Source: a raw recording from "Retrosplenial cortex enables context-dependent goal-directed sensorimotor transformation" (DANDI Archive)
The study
Thirsty head-fixed mice learn to lick for water within 1 s of a 3 ms single-whisker deflection, but only in one of two background noises, which alternate every 20 trials. Licking after a 10 ms tone is always rewarded. The authors ask how context changes cortical activity flow from sensation to movement.

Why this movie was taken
One of many task recordings, not chosen for its content. Awake mouse RD044, left dorsal cortex, widefield through cleared skull; no single cells. GCaMP6f in layer 2/3 excitatory neurons (line inferred): brighter means more population calcium, but blood volume also alters brightness. One dF/F panel, each pixel minus its 25th percentile, -1.8% black to +4.4% white; no haemodynamic, motion or bleaching correction. Anterior right, lateral up, midline bottom; top right is outside the brain. Each frame averages 15 raw frames (0.15 s). Pixels 27.8 µm; enlarged 2x. Events: 2.9 s whisker, pink noise (rewarded), lick ~3.3 s, water; 13.4 s tone, lick ~13.6 s, water; 25.7 s tone, brown noise (whisker unrewarded), lick ~26.0 s, water. Other movements unlisted. Approximate atlas positions (x,y %): whisker S1 36,42; S2 34,26; auditory 26,18; tongue/jaw S1 61,41, M1 74,52; anterolateral motor 80,66; whisker M1/M2 70,81; retrosplenial 43,90.

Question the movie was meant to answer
Does cortical fluorescence change around whisker, tone and lick events, where and when, and does it differ between trials?

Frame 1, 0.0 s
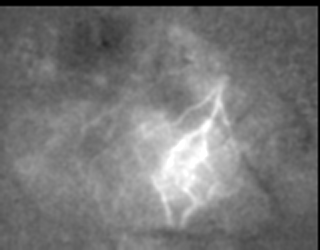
In this mouse's left dorsal cortex, layer 2/3 excitatory neurons report their pooled calcium through GCaMP6f, beneath a pial vascular network whose blood absorbs light. From other work, a whisker deflection excites whisker S1 and S2 within tens of milliseconds, and activity can then reach whisker motor cortex and, when the mouse licks, the tongue/jaw and anterolateral motor areas. The experiment asks whether background noise, which sets whether a whisker touch is worth a lick, changes that flow; the tone, always rewarded, is the comparison.

No listed stimulus has yet arrived, but the cortex is not uniform. Signal is highest between tongue/jaw S1 and the midline, probably over limb sensorimotor cortex, and extends toward whisker M1/M2. Whisker S1 and retrosplenial cortex are only modestly raised, and a posterolateral patch near auditory cortex and S2 is low. Ongoing activity, perhaps from an unlisted limb or body movement, could explain the diffuse glow. The strongest signal, however, follows branching vessels, which hold no GCaMP neurons. Blood there probably absorbs less than at its reference level, through narrower vessels or lower blood volume, or the brain has shifted slightly. This patch is therefore a mixed neural and vascular state, and one frame cannot separate them.

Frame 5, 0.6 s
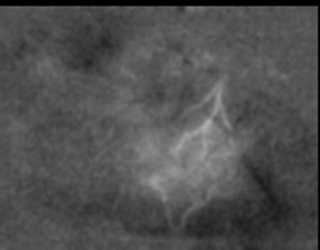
The limb-sensorimotor region is coming down from its earlier raised state with no listed stimulus, so this is ongoing dynamics, perhaps the end of an unlisted movement. The patch between tongue/jaw S1 and the midline stays strong until about 0.3 s, then falls sharply by 0.6 s, while whisker S1 and the posterior cortex dim more modestly. Losing a broad tissue signal within about 0.3 s suits layer 2/3 neurons firing less as GCaMP6f unbinds calcium, which typically takes a few hundred milliseconds.

Blood probably contributes too: the branches fade with the tissue but still stand out, as expected if a vascular offset lies over the neural signal. Arterioles dilating after the earlier activity could add absorption, though usually over a second or so. Medial frontal cortex near whisker M1/M2 and an adjacent vessel darken at 0.2 s, partly recover, then darken again, which suggests pulsation or brain movement more than neural suppression. The baseline before the whisker touch is therefore not steady.

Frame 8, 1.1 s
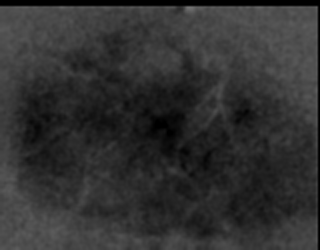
Layer 2/3 activity probably falls across most of the dorsal cortex, with no listed stimulus to drive it. The limb-sensorimotor glow fades through 0.8 s and is gone by 0.9 s. By then low patches have formed in far posterior, probably visual, cortex and between whisker and tongue/jaw S1; by 1.1 s they merge into a drop below reference spanning whisker S1, retrosplenial and motor areas.

The lateral and posterior margins change little, which argues against a simple lamp dip. Such a broad, quick fall suits a shared lull in synaptic drive, as in the slow cortex-wide fluctuations of quiet wakefulness, with GCaMP6f unbinding calcium. Delayed dilation after the earlier activity could deepen it by adding absorbing blood.

The bright vessels fade too, and another branch shows briefly at 0.9 s, so the vascular contribution I called an offset is not constant; vessel calibre or brain position is changing. The whisker touch, 1.8 s away, has no stable baseline.

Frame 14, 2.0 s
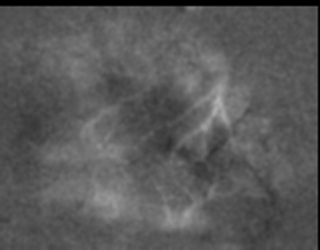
Layer 2/3 activity probably recovers from the lull region by region, still without a listed stimulus. Posterior cortex medial to whisker S1, probably parietal or visual, flickers up at 1.2 s but sinks again by 1.4 s. Frontal motor cortex begins to lift around 1.5 s. By 1.7 s lateral somatosensory patches and a medial, probably limb, patch have risen while whisker S1 and posterior cortex stay low. Posterior cortex follows abruptly by 1.8 s, and signal near retrosplenial cortex persists to 2.0 s.

This staggered order suits spontaneous activity spreading through long-range corticocortical or shared thalamic drive, perhaps with an unlisted movement. The posterior jump within about 0.15 s suits calcium entry better than blood flow, which weakens delayed dilation as the main cause of the earlier drop.

The vessels brighten again, some beside dark edges, so brain displacement or changing vessel calibre probably contributes. Whisker S1 recovers incompletely, still before its touch.

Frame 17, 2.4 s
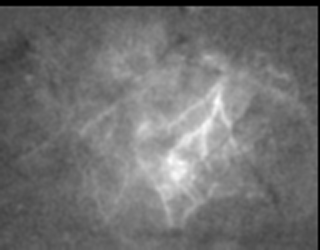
Layer 2/3 neurons probably fire strongly in limb sensorimotor cortex, still about 0.5 s before the whisker touch. The region between whisker and tongue/jaw S1, low at 2.0 s, fills in by 2.2 s. At 2.4 s a compact patch medial to it, probably hindlimb or forelimb cortex, jumps well above its surroundings, with a smaller focus anteromedial to whisker S1. Meanwhile the patch near retrosplenial cortex fades, so activity shifts forward rather than rising everywhere.

An onset within about 0.15 s suits calcium entry, and the patch spreads beyond any vessel branch. An unlisted limb movement, with motor drive and returning touch and muscle signals, could explain it; spontaneous activity remains possible.

The vessels brighten alongside, as they did with the limb glow at the start. The arterial trunk's contrast against its flanks was lowest near 1.2 s and has levelled off by about 2.2 s, so a mild dilation has probably ended. The further brightening is shared with the tissue and is probably neural light spreading over the vessels. Whisker S1 and lateral cortex near S2 also rise modestly, so any whisker response will start from a changing baseline.

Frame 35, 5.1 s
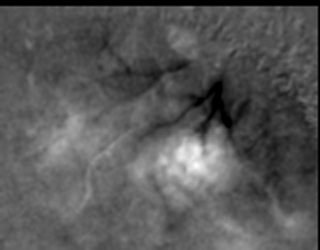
The whisker touch probably excites somatosensory cortex briefly, then movement and rewarded licking engage sensorimotor cortex and blood vessels respond. Limb, whisker and lateral cortex dim until 2.85 s. At 3.0 s two foci rise together by about 1%: one in lateral cortex bordering S2 and auditory cortex, one just posteromedial to the marked whisker S1; S2 follows by 3.15 s. Whisker input to S1 and S2 fits this pairing, but one trial on a moving baseline cannot prove it.

Limb cortex jumps at 3.15 s with rough relief and a glaring posterior vessel, so movement probably begins before the listed lick. A focus near tongue/jaw S1 appears at 3.45 s, forelimb signal strengthens from 3.6 s and a posterolateral, probably visual, patch from 3.75 s. In a calcium-insensitive GFP mouse, licking also brought about 1% of limb-area brightening, so compact foci are the safer neural evidence. Glare near the frontal midline at 4.2-4.7 s sits at vessel ends, as in that mouse, and is probably venous or displacement.

The arterial tree stays bright until 4.2 s, matches its surroundings at 4.7 s and is strongly dark by 5.1 s, as expected for dilation 1.5-2 s after the lick. Brightness is measured against each pixel's low quartile, so a bright tree is probably at usual calibre. Frontal dimming at 5.1 s may be haemodynamic.

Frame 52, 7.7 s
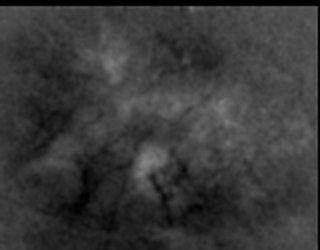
Post-lick hyperaemia peaks and then clears, exposing new bursts of layer 2/3 activity. The dark tree widens from its lateral trunk into medial branches and surrounding tissue until 6.0-6.3 s, about 3 s after the lick, then thins and nearly vanishes by 7.7 s. This fits arterioles, probably of the middle cerebral supply, dilating and then recovering. Frontal cortex brightens as the tree fades, supporting a haemodynamic cause for its dimming.

Limb cortex stays active beneath this, with a brief focus anteromedial to whisker S1 at 6.0 s. At 7.2 s, its posterior part and a compact patch near S2 flare together, then mostly subside by 7.7 s. That speed suits calcium. With no listed stimulus, paired S1-S2 activation probably reflects touch or muscle signals from an unlisted movement. Medial frontal signal also falls and posteromedial branches darken, so slower vascular effects probably remain.

A posterior vessel brightens with the rough relief at 5.1 and 6.8 s, so it is probably a vein displaced by brain movement.

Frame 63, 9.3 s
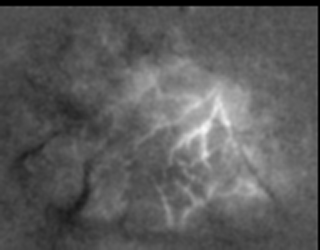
Layer 2/3 neurons in limb sensorimotor cortex probably fall quiet while the arteries above them return from dilation to their usual calibre. The limb patch collapses between 7.7 and 8.0 s, and a deep trough spreads toward whisker and tongue/jaw S1 by 8.2-8.4 s, while a small focus near S2 and auditory cortex persists to about 8.7 s. The abrupt, regional start suits calcium falling as movement or shared synaptic drive ends; added blood after the 7.2 s flare may deepen it.

The arterial tree brightens from its lateral trunk at 8.2 s into finer medial branches by 9.3 s. A branch near the midline turns from dark to bright, as expected when dilation ends. The trunk's contrast against neighbouring tissue climbs back to its level before the lick by about 8.6 s and then flattens. This is recovery, with no clear undershoot or constriction beyond it. It begins with limb cortex dark, supporting calibre change over limb movement.

Tissue around the trunk brightens slowly alongside, so reduced absorption may mimic neural recovery there. Posterior vessels that glared during the earlier movement now stay dark, perhaps veins, a separate territory or a brain not yet back in its usual position.

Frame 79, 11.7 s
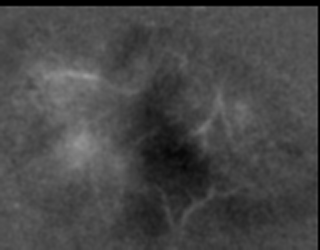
Layer 2/3 activity probably passes through somatosensory cortex in sequence, then falls quiet in the limb area, with no listed stimulus. A focus anteromedial to whisker S1, where brief foci appeared at 2.4 and 6.0 s, builds by 9.8 s and sharpens at 10.1 s. By 10.5 s the rise is broad; by 10.9 s it concentrates posteromedially, probably in hindlimb or trunk cortex. Sequential touch or muscle feedback from an unlisted movement could explain this, as could a spontaneous wave.

The arterial tree fades from 10.5 to 11.7 s, but mostly with the tissue around it: its contrast against that tissue falls only by about a third, so dilation after the burst is at most mild. Limb cortex plunges between 11.3 and 11.7 s while remaining branches stay brighter than the tissue, so reduced firing probably dominates, with some added microvascular blood possible. Meanwhile a posterior, probably visual, patch brightens, so the lull is regional.

The dark posterior vessels nearly vanish at 10.5 s, just after a jolt of rough relief, and partly return at 10.9 s with a frontal line, which favours brain movement over a stable venous or arterial change.

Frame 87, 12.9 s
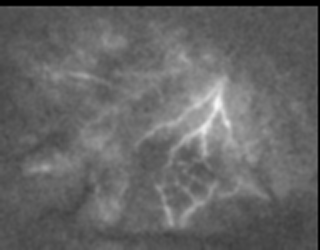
Layer 2/3 activity over limb sensorimotor cortex climbs out of its lull while the arteries there stay near their usual calibre. The trough is still deep at 11.8 s, when only the lateral trunk stands out. The branches brighten steadily to 12.9 s, and so do the midline ones, but the tissue beside them brightens almost as much. The trunk gains only modest contrast, as expected if a mild dilation ends while neural light returns around it. Fine tortuous links emerge within the limb area, probably pial collaterals joining middle and anterior cerebral territories.

Lateral somatosensory cortex and tissue near retrosplenial cortex rise from about 12.2 s, and most of the cortex follows by 12.8 s, while limb cortex lags. Renewed firing probably drives much of this; less absorbing blood could contribute around the trunk. The posterior, probably visual, patch vanishes by 11.8 s; a separate far-posterior focus flares at 12.9 s, fast enough for calcium. Bright-dark paired lines frontally suggest some movement. The baseline is therefore rising in most areas, with limb cortex still low.

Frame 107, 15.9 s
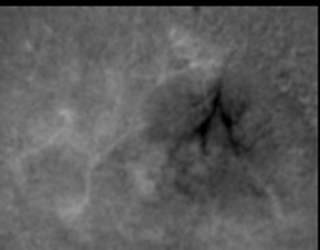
Layer 2/3 neurons in auditory cortex answer the tone, those in forelimb sensorimotor cortex then fire around the lick, and their arterial supply later dilates. At 13.5 s, in the first frame to follow the tone, auditory and neighbouring lateral cortex brighten abruptly by about 1%, in two lobes, and fade within 0.3 s. Limb cortex is still low then. By 13.65 s, as the lick begins, an intense focus lights medial to tongue/jaw S1, probably in forelimb cortex, with a second in hindlimb cortex; both peak near 13.8 s. They weaken by 14.1 s, and the forelimb focus rebounds at 14.4 s with an anteromedial lobe before fading by 14.8 s. Motor commands and tongue, jaw or paw feedback could all contribute.

Whisker S1 and cortex near S2 and auditory cortex darken from 13.8 s, then recover by 15.0-15.5 s. Reduced firing is possible, but rough relief and displaced vessel edges make brain movement a strong alternative.

The arterial tree fades by 14.8 s, is dark by 15.5 s and darkens further by 15.9 s. This matches the timing after the whisker-trial lick, supporting a repeatable dilation that now masks neural signal in frontal and limb cortex.

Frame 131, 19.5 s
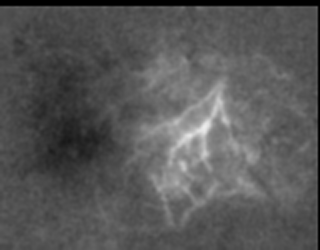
Layer 2/3 neurons in posterior limb cortex fire a brief burst, then probably fall silent as arterioles there recover from dilation. At 16.5 s a patch in probable hindlimb or trunk cortex flares with a focus near S2, repeating the 7.2 s pairing. No stimulus is listed, so touch or muscle feedback from a movement could drive both. The flare is nearly gone at 17.1 s, and by 17.7 s a deep trough covers the limb site and extends toward S2. Added blood probably deepens it, but most of it lifts by 18.3 s, which suits a short neural lull.

The arterial trunk recovers first. Medial branches are dark at 17.1 s, perhaps dilated by the local burst. By 18.3 s the trunk is bright, and finer and midline branches follow by 19.5 s. The recovery is complete about 5 s after the lick, as after the whisker trial, and stops at roughly the contrast seen before the licks, so the arteries return to their usual calibre without a clear undershoot.

Posterior, probably visual or parietal, cortex flashes at 18.3 s, then darkens through 19.5 s, so the lull is regional.

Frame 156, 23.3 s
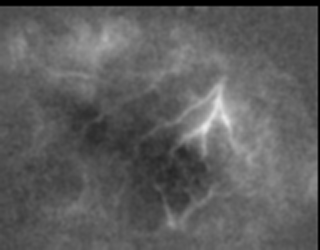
Layer 2/3 neurons in auditory cortex and neighbouring lateral cortex, possibly reaching S2, become active with no listed tone. Two foci appear at 20.1 s, sharpen at 20.7 s, fade by 21.3 s and return broader at 22.6-23.3 s. They sit where the 13.5 s tone response appeared, which supports an auditory identity. The background noise may have switched to brown before the 25.7 s trial, but no switch time is listed; self-made sound, movement or spontaneous activity could also explain them.

The posterior low lifts by 20.1 s as limb cortex dims, its arteries still bright, so vessel and tissue signals separate again. The strongest event follows at 21.6 s, when limb cortex flares to about 4% with a smaller focus anteromedial to whisker S1. That flare is already fading at 22.1 s as a probable visual or parietal focus brightens, and by 22.6 s limb cortex plunges, which suits calcium falling after a burst. The trunk dims too but is bright again by 23.3 s; its contrast barely changes, so it probably loses overlying neural glow. The fine links stay faint as the trough spreads toward whisker S1, so some local dilation may add absorption.

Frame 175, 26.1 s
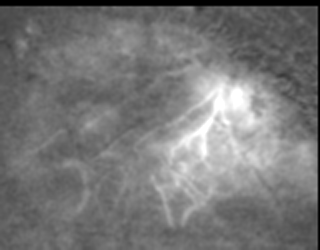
Layer 2/3 neurons in auditory cortex answer the tone, and those in tongue/jaw sensorimotor cortex then fire strongly as the mouse licks. At 25.8 s auditory and neighbouring lateral cortex jump by about 1%, in two lobes matching the response to the first tone, and decline by 26.1 s. About 0.1 s after the lick, an intense focus appears between tongue/jaw S1 and M1, with signal extending into anterolateral and frontal motor cortex; none of this stands out at 25.6 s. Lick commands and early tongue or jaw feedback could both contribute. Rough relief and doubled midline branches show movement, which probably distorts the focus but hardly explains its breadth.

Beforehand, the limb trough fills by 24.1 s as a posterior, probably visual, patch flares. Activity then appears posteromedial to whisker S1 before fading, so the tone meets a falling baseline there and in limb cortex.

The arterial tree stays bright at the lick, as expected because dilation followed earlier licks by 1-2 s. The focus lies farther anterolateral than the forelimb focus seen equally soon after the earlier tone lick. Timing alone cannot explain this; a different first movement, the baseline or context could.

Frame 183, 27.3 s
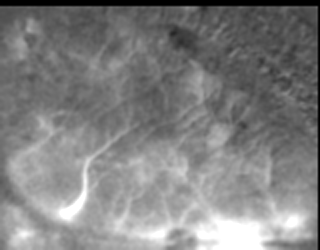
Licking probably recruits layer 2/3 neurons in sequence from tongue/jaw toward limb cortex, before whole-brain movement swamps the signal. The tongue/jaw focus holds to about 26.4 s and fades by 26.6 s, as a patch lights up between the arterial branches medial to it, probably in forelimb sensorimotor cortex. It peaks near 26.7 s while a second patch grows posteromedially, probably in hindlimb cortex, and stays strong at 26.9 s as the first declines. Compact foci rising within 0.15-0.3 s suit calcium; paw or postural movement during drinking, with its touch and muscle feedback, could drive them. The forelimb patch occupies the site lit within about 0.1 s of the earlier tone lick, so the same site is recruited some 0.3 s later here, after tongue/jaw cortex. The order of recruitment therefore differs between the two trials, for reasons one pair cannot settle.

By 27.2 s both patches have largely collapsed. The arterial tree, already thinning, loses its brightness about 1.2 s after the lick, as expected for early dilation. However, doubled vessel edges, a glaring midline and a very bright posterior vessel suggest brain displacement, so neither decline can be read cleanly.

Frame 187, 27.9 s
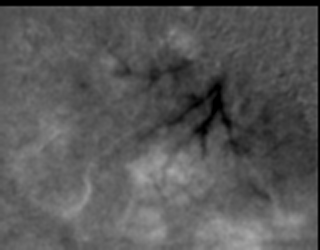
Arterioles supplying frontal and tongue/jaw sensorimotor cortex probably dilate after the lick, while layer 2/3 neurons in limb cortex are active again. The tree first darkens along its lateral trunk at 27.6 s, then deepens through its branches by 27.9 s, when a more lateral tree near S2 also darkens. Reaching this state about 1.9 s after the lick matches both earlier rewarded trials, so this timing gives no hint of a context effect. The midline branches have only lost their brightness, suggesting that the anterior cerebral supply lags.

Limb cortex brightens from 27.4 s as paired foci, sharpest at 27.6 s and still raised at 27.9 s, against the absorbing blood nearby; continued paw or postural feedback could explain this. Brief foci beside tongue/jaw S1 at 27.4 s and lateral to M1 at 27.6 s could reflect continued licking, but residual movement may contribute. The midline glare and bright posterior vessel fade gradually, as expected if the displaced brain settles back.

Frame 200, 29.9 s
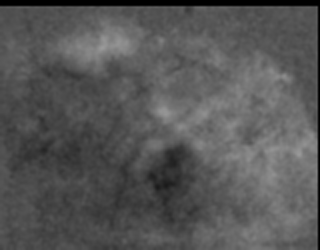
Frontal hyperaemia peaks and clears, while layer 2/3 activity in limb cortex flares, shifts laterally and probably falls silent. The trunk and surrounding tissue are darkest at 28.2 s, about 2.2 s after the lick, then thin until nearly gone at 29.6 s. The trunk matches its surroundings again about 3.8 s after the lick, close to the 4.2 and 3.7 s of the earlier trials, so the duration gives no hint of a context effect. Midline branches darken by 28.5 s and persist to 29.6 s, supporting a lagging anterior cerebral supply.

Posterior limb cortex flares at 29.1-29.3 s, then a compact focus anteromedial to whisker S1 dominates at 29.6 s. By 29.9 s only a weaker, more lateral focus remains beside a sharp limb trough. This speed suits calcium, perhaps from sequential paw feedback, although added blood may deepen the trough.

Auditory cortex and neighbouring lateral cortex brighten from 29.7 s without a listed tone, at the sites that answered both tones. The posterior bright vessel has largely gone by 28.8 s, and surface relief returns only briefly near 29.4 s, suggesting that the brain has mostly settled.

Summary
Layer 2/3 neurons raise GCaMP6f fluorescence when active, while pial vessels absorb more light as they fill with blood. The movie mixes both signals. Before any listed stimulus, limb sensorimotor cortex dims from 0.3 to 0.9 s, then flares at 2.4 s, probably with unlisted movement or spontaneous drive. The whisker touch is followed at 3.0-3.15 s by small paired foci near whisker S1 and in S2 and lateral cortex, and both tones by a brief two-lobed rise in auditory cortex (13.5 and 25.8 s). Sensorimotor signal then rises around each lick: broadly in limb cortex from 3.15 s, in forelimb and hindlimb cortex at 13.65-13.8 s, and at 26.1-27.0 s from tongue/jaw through forelimb to hindlimb cortex. The arterial tree over this region turns dark by 5.1, 15.5 and 27.6 s, about 1.5-2 s after each lick, suggesting dilation, then recovers. Between trials, limb cortex alternates between flares (7.2, 10.9, 16.5, 21.6, 29.3 s) and troughs (8.2, 11.7, 17.7, 22.9, 29.9 s), and posterior and lateral cortex often change independently.

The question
Yes for the events, only partly for differences. Each tone raises auditory cortex by about 1% within its first frame or so, before the lick signals. The whisker touch brings a rise of similar size near whisker S1 and in lateral cortex; it rests on one trial and a moving baseline, so it is probable. Sensorimotor signals follow around each lick, then arterial darkening. Movement distorts the images around licks, and the foci cannot separate motor command from feedback. The two tone trials reach similar peak strength but differ in order: forelimb cortex is lit within about 0.1 s of the first tone lick, whereas tongue/jaw cortex leads in the second, in brown noise. Context is not shown to be the cause, because another brown-noise tone lick from this mouse centred on limb cortex, and baseline and movement differ. Hyperaemia lasts about equally long in all three trials. With one whisker trial, and none in brown noise, the movie cannot test the effect of context on whisker processing.

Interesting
1. Arteries over sensorimotor cortex darken after each lick and regain their earlier contrast about 5 s after the first two, without a clear undershoot. They look bright between licks because each pixel is compared with its low quartile, which lies near the dilated state. A mouse with calcium-insensitive GFP shows similar darkening after a lick, so calcium is not needed for it. In other work, arteries of limb cortex dilate with locomotion [PMC7556878]; arousal could also drive it. Imaging vessel diameter with a 405 nm or green-reflectance channel, plus pupil tracking, would test this.

2. Limb cortex repeatedly flares and then falls into a sharp trough, sometimes while its arterial trunk stays bright (23.3 s). This could be a neural lull after movement, with local blood adding absorption. I am moderately confident of a neural part. Haemodynamic correction, paw video and electrode recordings would separate them.

3. The auditory sites that answer both tones also brighten at 20.1-23.3 and 29.7-29.9 s without a listed tone. Noise switching, self-made sound, movement or spontaneous activity could explain this. The brightening and its shared site are clear, the cause unknown. Microphone and noise-switch records would help.

